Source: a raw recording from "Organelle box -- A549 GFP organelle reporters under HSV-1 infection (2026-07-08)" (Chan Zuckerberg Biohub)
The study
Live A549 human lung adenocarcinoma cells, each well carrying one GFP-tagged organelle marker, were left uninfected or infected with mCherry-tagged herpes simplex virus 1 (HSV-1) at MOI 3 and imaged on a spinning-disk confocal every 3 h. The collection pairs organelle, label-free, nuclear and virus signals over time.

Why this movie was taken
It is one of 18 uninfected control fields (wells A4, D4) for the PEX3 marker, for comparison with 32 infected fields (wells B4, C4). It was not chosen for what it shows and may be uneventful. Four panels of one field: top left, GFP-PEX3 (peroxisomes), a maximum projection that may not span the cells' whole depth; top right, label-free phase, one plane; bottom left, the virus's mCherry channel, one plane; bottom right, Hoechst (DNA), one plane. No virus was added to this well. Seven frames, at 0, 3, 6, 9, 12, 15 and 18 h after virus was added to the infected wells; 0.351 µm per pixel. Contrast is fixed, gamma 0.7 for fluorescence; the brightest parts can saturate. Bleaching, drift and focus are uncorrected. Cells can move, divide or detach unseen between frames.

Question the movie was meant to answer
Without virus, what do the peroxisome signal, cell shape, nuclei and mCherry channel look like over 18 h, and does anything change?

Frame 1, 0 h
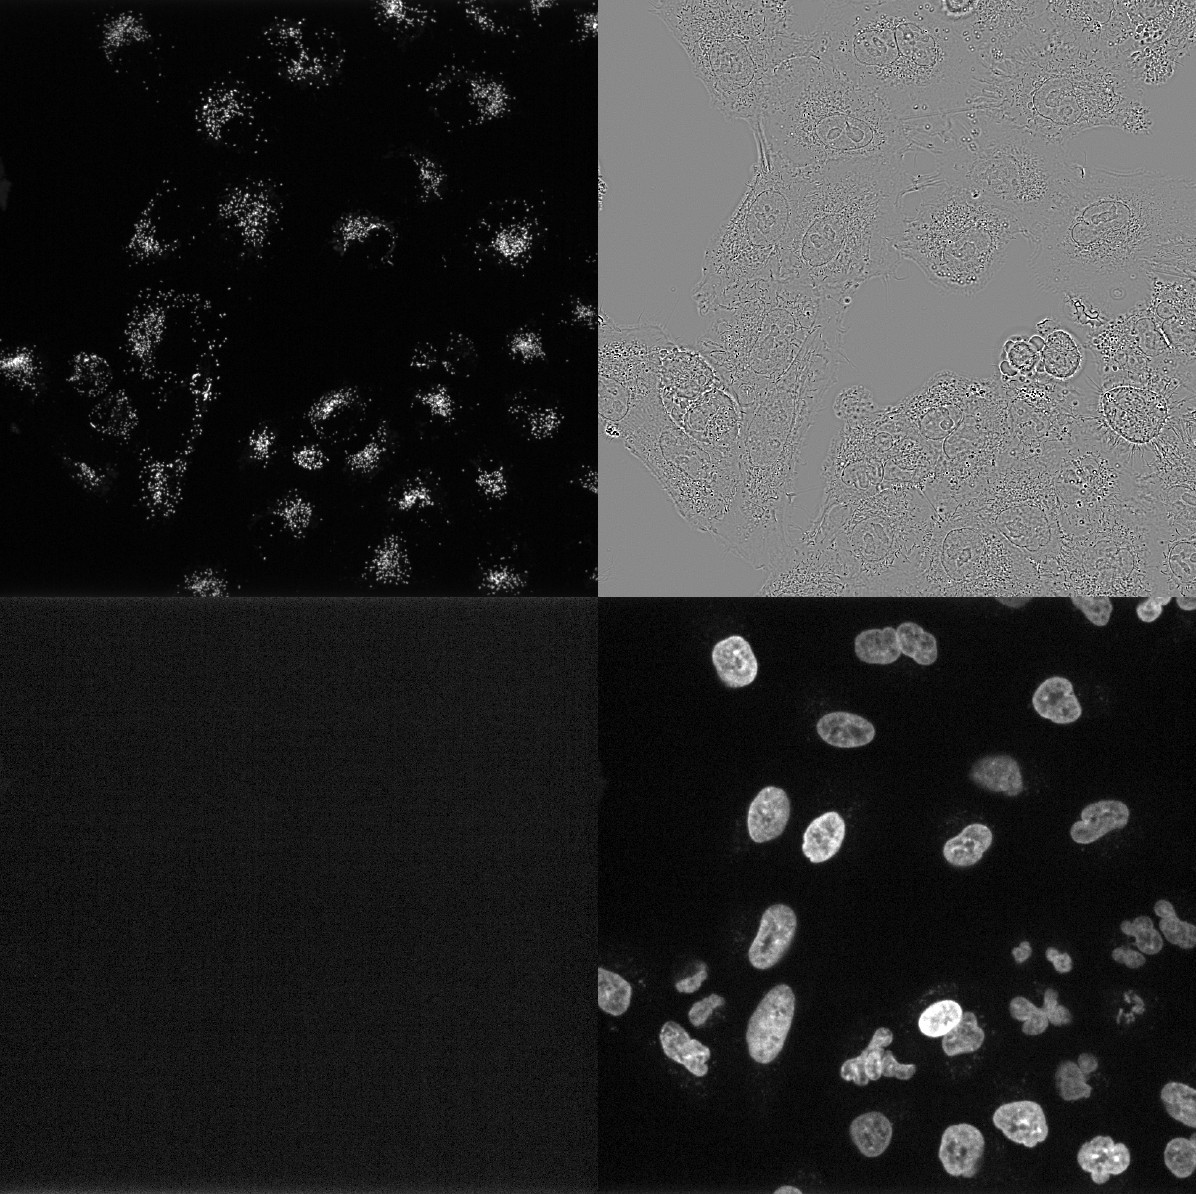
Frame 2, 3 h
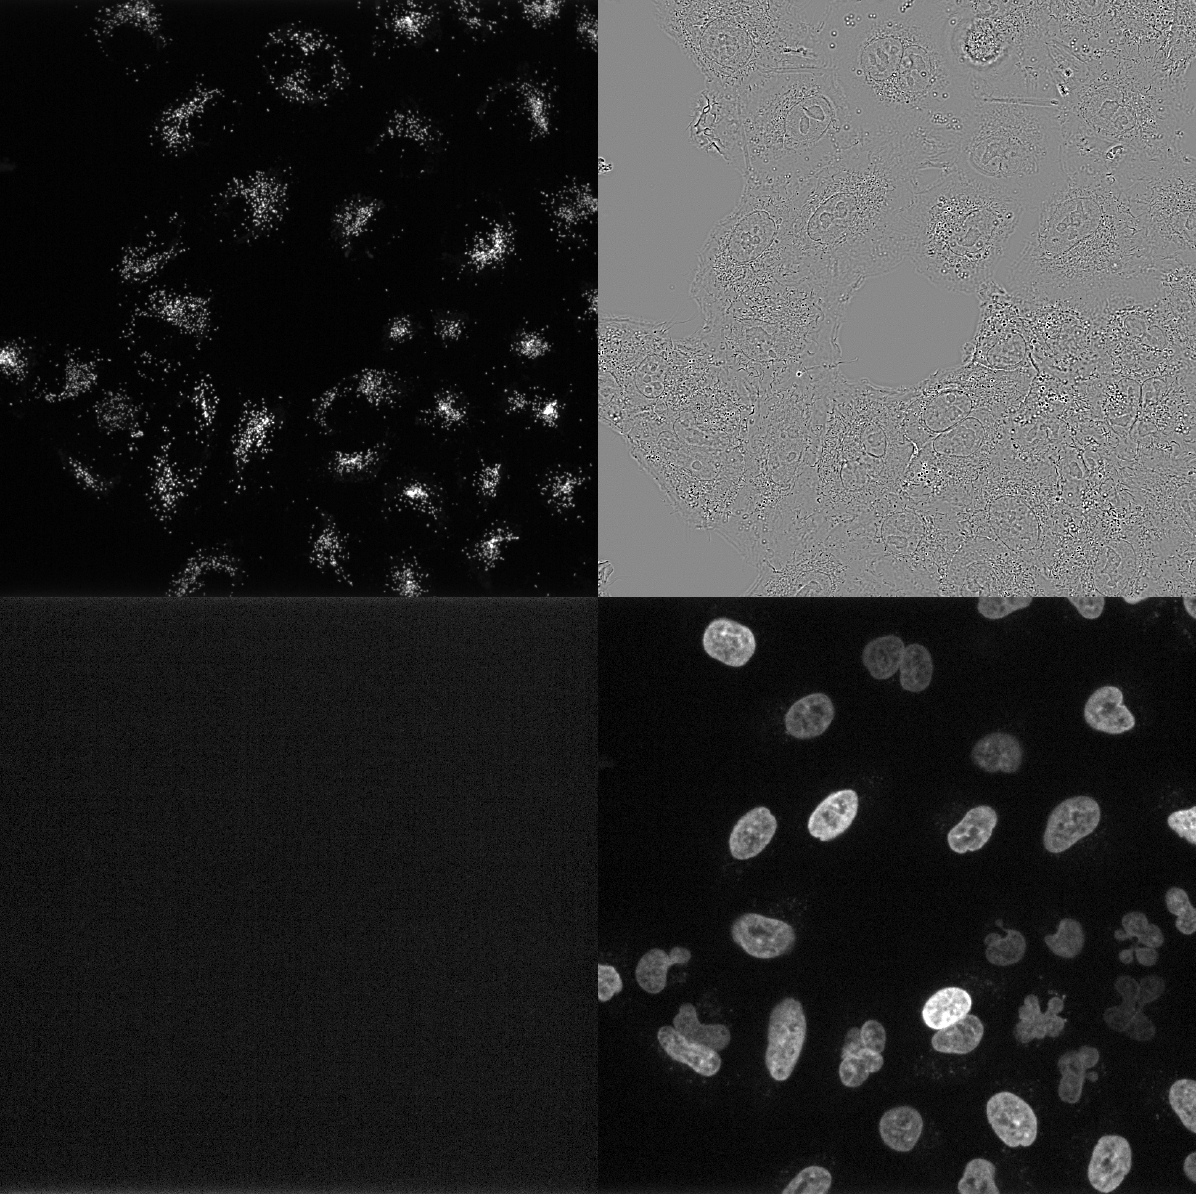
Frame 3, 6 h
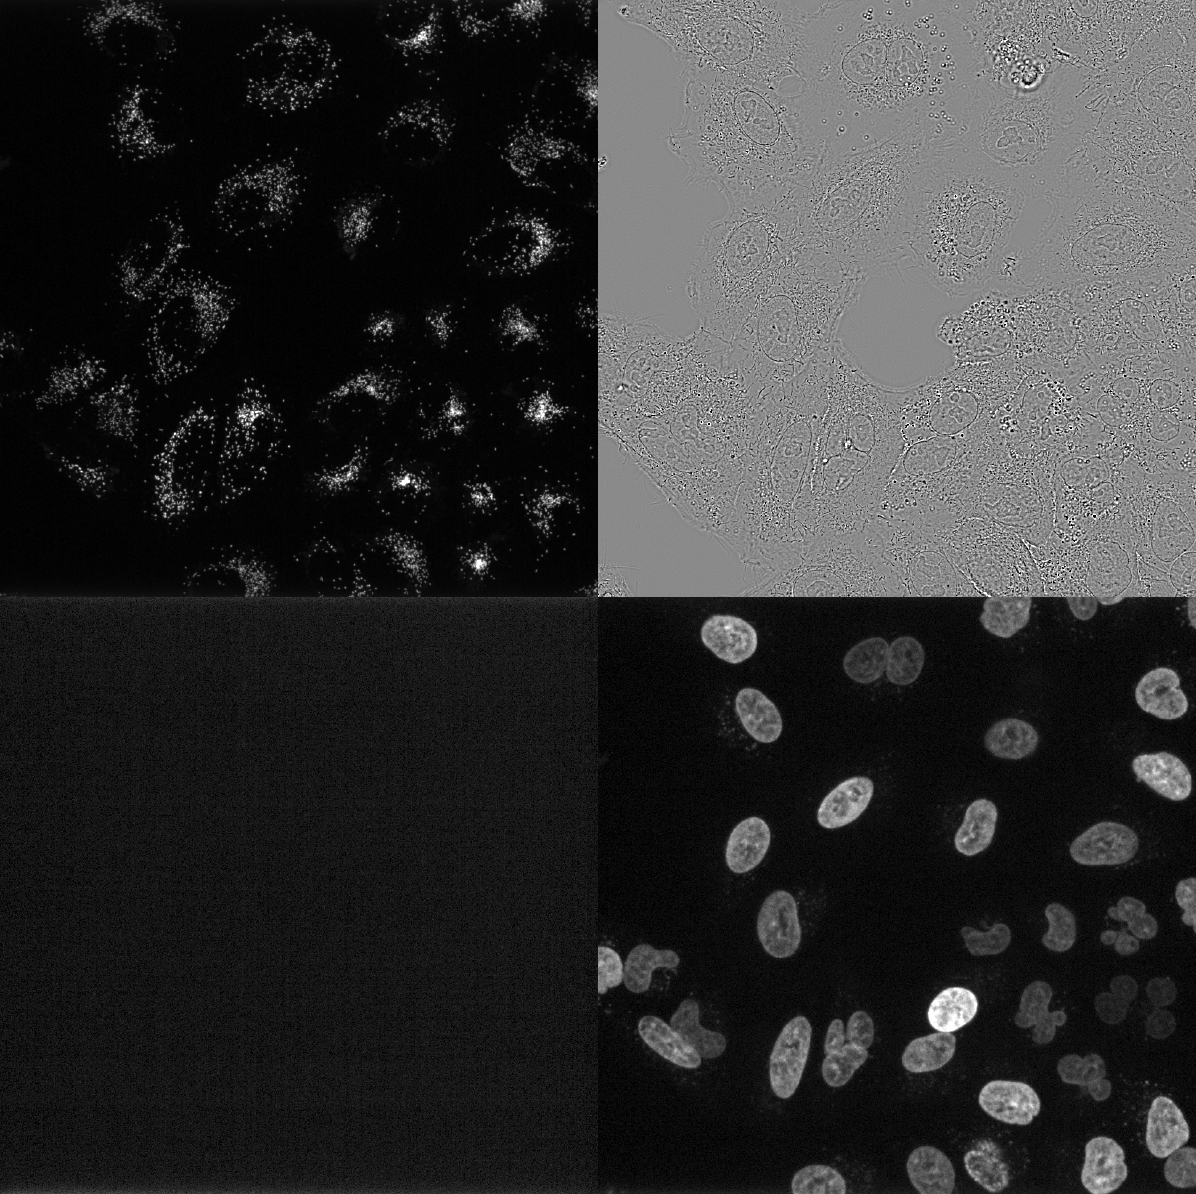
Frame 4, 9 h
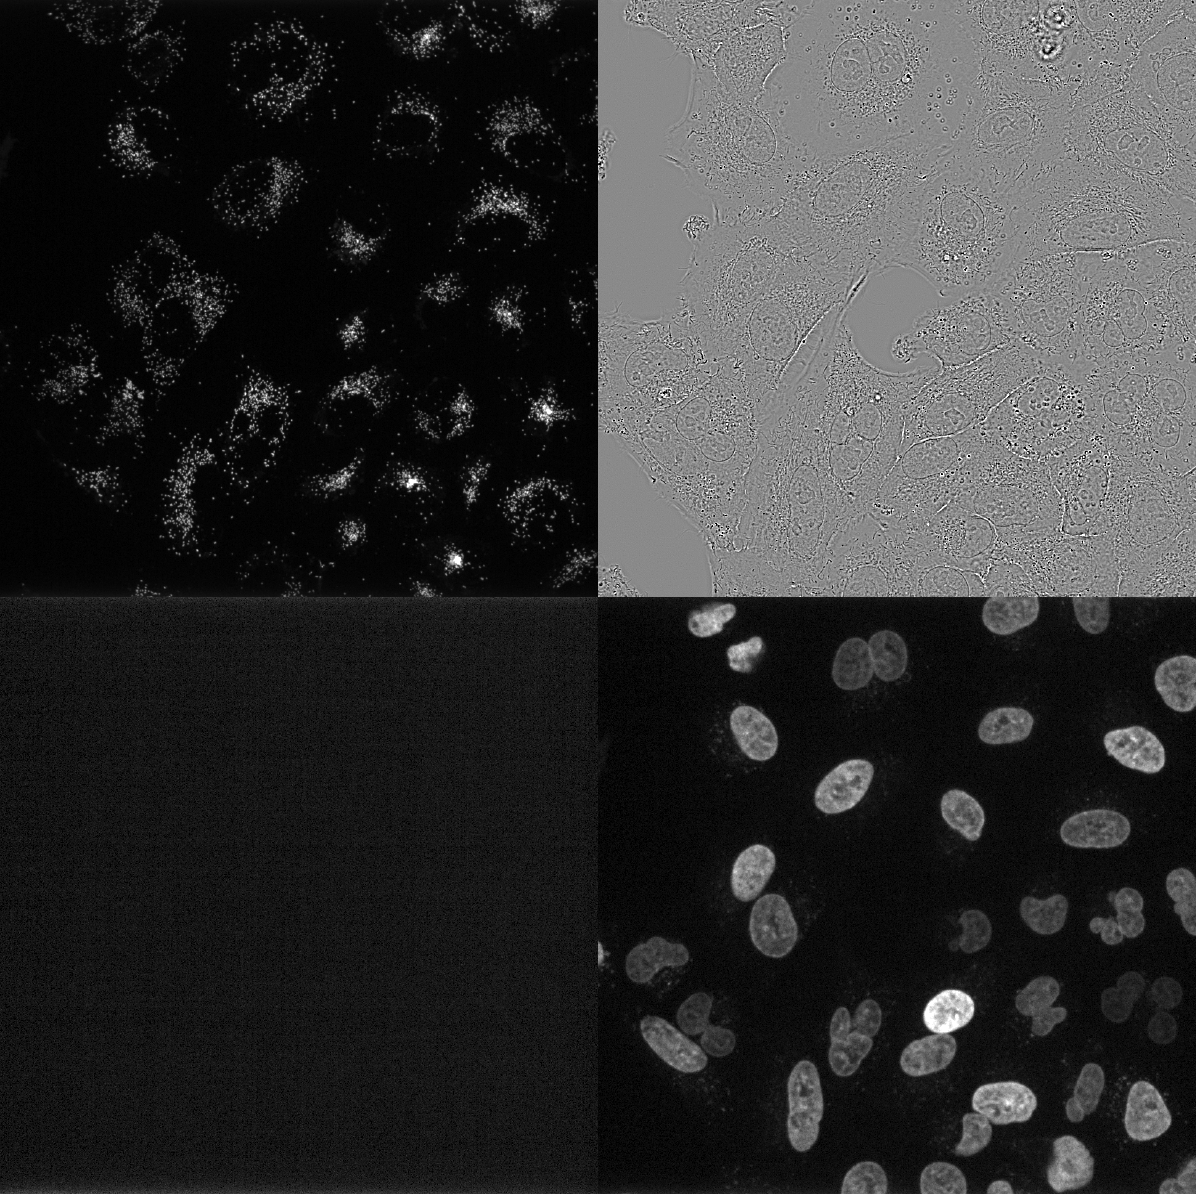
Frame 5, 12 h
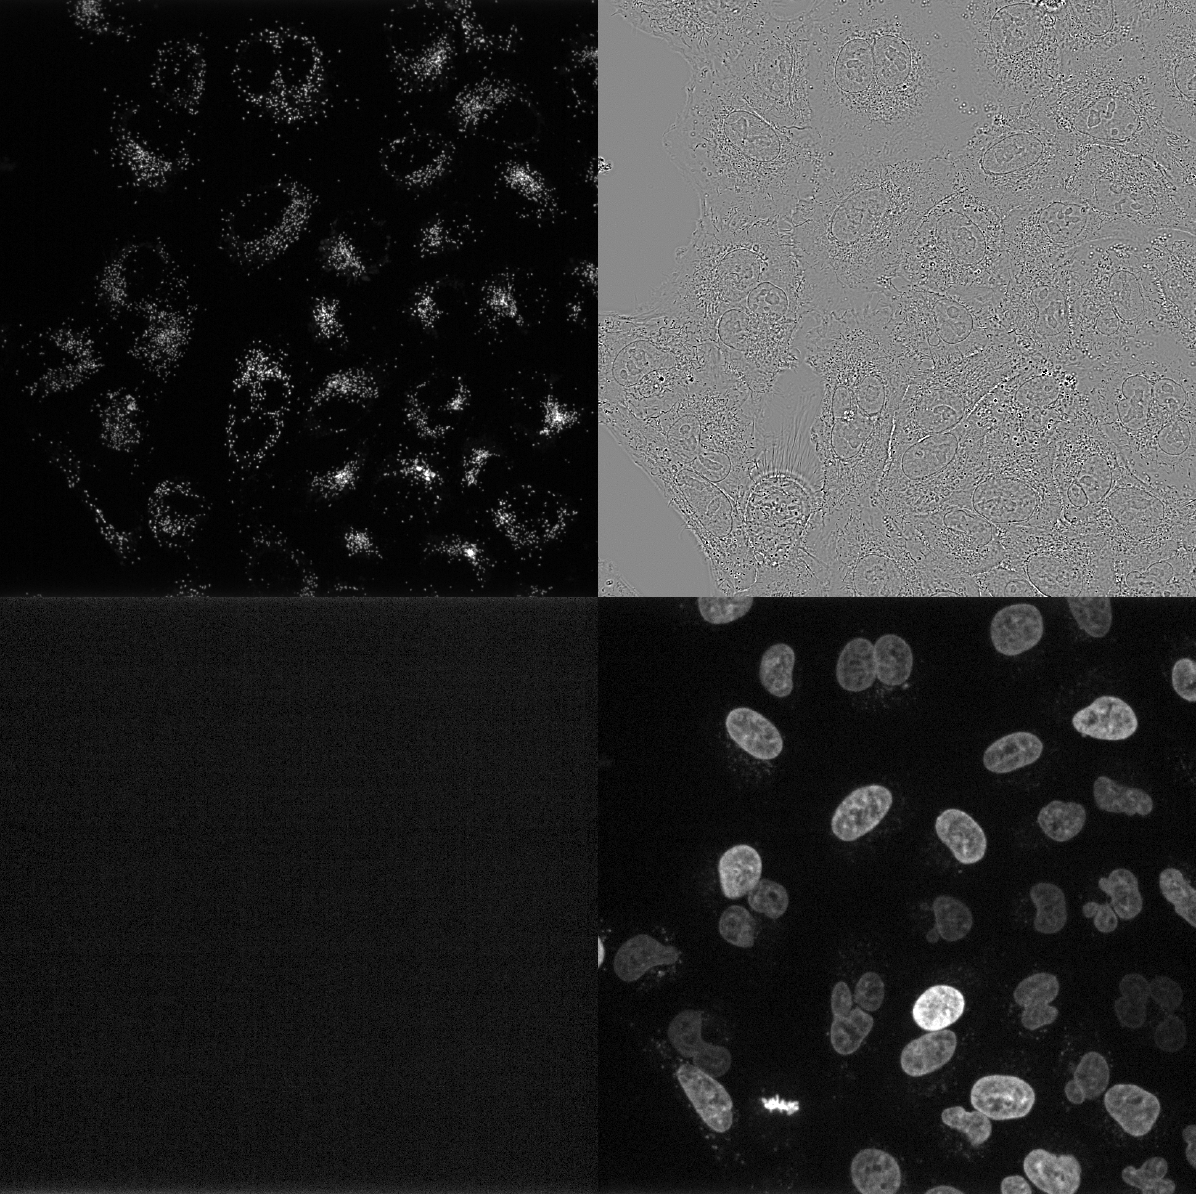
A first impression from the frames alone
Extranuclear Hoechst puncta increase and are uneven between cells. Earlier measurements found about a threefold rise per field, and a larger rise in two other controls. The close-ups show the puncta form halos around particular cells. One halo surrounds the bright nucleus, which suggests dye load, but another surrounds the binucleate cell whose nuclei are not bright, so dye load alone does not explain it. Mitochondrial DNA, dye trapped in lysosomes and mycoplasma remain possible. Focus drift could contribute.

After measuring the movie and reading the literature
DNA-dye specks slowly build up outside nuclei
In all four uninfected fields examined, small specks of a blue DNA dye outside the nucleus became about three to six times more numerous over 18 hours and were unevenly shared between cells; what they are was not tested, and dye collecting in lysosomes is the likeliest ordinary reason.

What is untested comes first: no lysosome or mitochondrial label, z-stack, unstained control, freshly stained 18 h sample or mycoplasma test exists here, so the identity and cause of the specks are inference.

What is seen is solid. In 4 of 4 uninfected fields from two wells, small Hoechst specks outside nuclei increase over 18 h: 45 to 202 in the main field, and 142 to 555, 101 to 513 and 73 to 502 in the others, a net three to six-fold rise after subtracting false spots. More cells and more spread cytoplasm explain part; density in PEX3-positive cytoplasm still rises 2.3 to 4.7-fold. Detection of moderately bright synthetic spots stays near 90% or above throughout, and summed nuclear dye falls meanwhile. The course is not perfectly smooth: one control dips at 3 h and the main field is flat from 15 to 18 h.

The specks are uneven between cells beyond chance in 24 of 28 control frames, but only 2 of 4 fields at 0 h. Nuclear brightness (rho 0.19), area (0.23) and focus (-0.02) together explain 9% of the rank variance, so the first reader was right that dye load alone fails. The binucleate cell climbs from 1 to 12 specks, with nuclei dimmer than the field median until 12 h. The brightest nucleus's halo fades and returns (5 at 12 h, 31 at 15 h, looser mask), a warning that one optical plane governs any single cell's count.

The most economical reading, about 50%, is Hoechst slowly collecting in acidic vesicles. A different blue dye is known to reach lysosomes in 3 to 7 h, and A549 cells vary in pumping Hoechst out. Several measurements do not favour this reading. The specks carry a small but focal excess in the mCherry channel, 1.4 units against 57 in Hoechst, not larger at brighter specks, so autofluorescence stays open; there is no focal PEX3 signal. Specks outside PEX3-positive cytoplasm rise proportionally more, and appear far from nuclei late in two controls, though never in the main field, so mycoplasma is not closed. Mitochondrial DNA also remains possible.

Two of two infected fields show no net rise (74 to 73; 123 to 101). HSV-1 is reported to remove mitochondrial DNA (abstract), but infected cells also lose cytoplasmic area, so this identifies nothing.

The record has no paper. I found no published Hoechst time course like this, but dye moving into vesicles is a known kind of behaviour. The practical message is a caution: in these fields, cytoplasmic Hoechst specks change with time without virus.

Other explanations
1. Mitochondrial DNA nucleoids becoming more visible (~15%). For: DNA dye, cytoplasmic specks; HSV-1 is reported to deplete mtDNA, matching the flat infected fields. Against: rises while nuclear dye falls; clustered and uneven. Untested.
2. Flattening, focus or single-plane sampling as main cause (~12%). For: PEX3 area grows; the bright cell's count jumps 5→31 between 12 and 15 h. Against: sharpness uncorrelated (rho -0.02); density per PEX3 area still rises 2.3–4.7-fold. Likely partial contributor.
3. Autofluorescence/lipofuscin, possibly from violet illumination (~12%). For: focal mCherry-channel excess of 1.4 units at specks. Against: about 2% of the Hoechst contrast (channel scales not comparable), no focal GFP, not larger at brighter specks. No unstained control.
4. Mycoplasma (~5%). For: specks outside PEX3-positive area rise to 13.9–17.9 per 10^4 px in three controls, and distant specks appear late in two (A4_0 24.0; D4_5 79.7 in a very small area). Against: main has none beyond 50 px in any frame. PCR needed.
5. Engulfed apoptotic DNA debris (~3%), untested.

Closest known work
Nearest opened: PMC7044336 (passages): MitoBlue, a blue bisamidine dye, moves from mitochondria to LysoTracker-positive vesicles by 3–7 h. Same: blue dye gathering in vesicles over hours. Differs: another dye, not a nuclear stain, with co-labels. Left as new: only the Hoechst speck time course in 4 A549 fields and its weak tie to nuclear brightness.
PMC12270630 (opened, passages): extranuclear Hoechst specks as mycoplasma or host DNA; says mtDNA is insufficient to interfere. Differs: no time course.
PMC5113006 (opened, passages): variable ABCG2-dependent Hoechst handling in A549. Differs: flow cytometry; no specks in passages read.
PMC11468280, PMC10906819, PMC4916289 (opened, word-searched only): Hoechst 33342 live labelling; no cytoplasmic specks described in what was returned.
PMC7674423 (abstract only): Hoechst has three protonatable nitrogens.
PMC13585023, PMC8609356 (abstracts only): HSV-1 and UL12.5-linked mtDNA loss or release.

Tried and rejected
Loose nuclear mask left dim nuclei unmasked and gave 48 false far-field spots at 18 h in the main movie; strict mask gave zero, and per-cell statistics were redone with it. PEX3 bleed-through: whole-territory shifts gave apparent GFP enrichment in most control frames (z up to 4.7); radial profiles show no focal peak, so this is shared location, not bleed-through. Changed detection sensitivity rejected with synthetic spots in all four controls. Focus as predictor: no correlation. Full single-cell tracking was not achieved; cell-frames in the pooled correlation are not independent, and neighbouring territories mix.
Raw-data processing: Hoechst is one plane, not a projection or average, so projection cannot create the rise. Plane choice can change which specks are sampled; downsizing and video coding could merge or hide small specks but were the same at every time. PEX3 is a maximum projection, so the cytoplasm area used for normalising is not the area in the Hoechst plane.

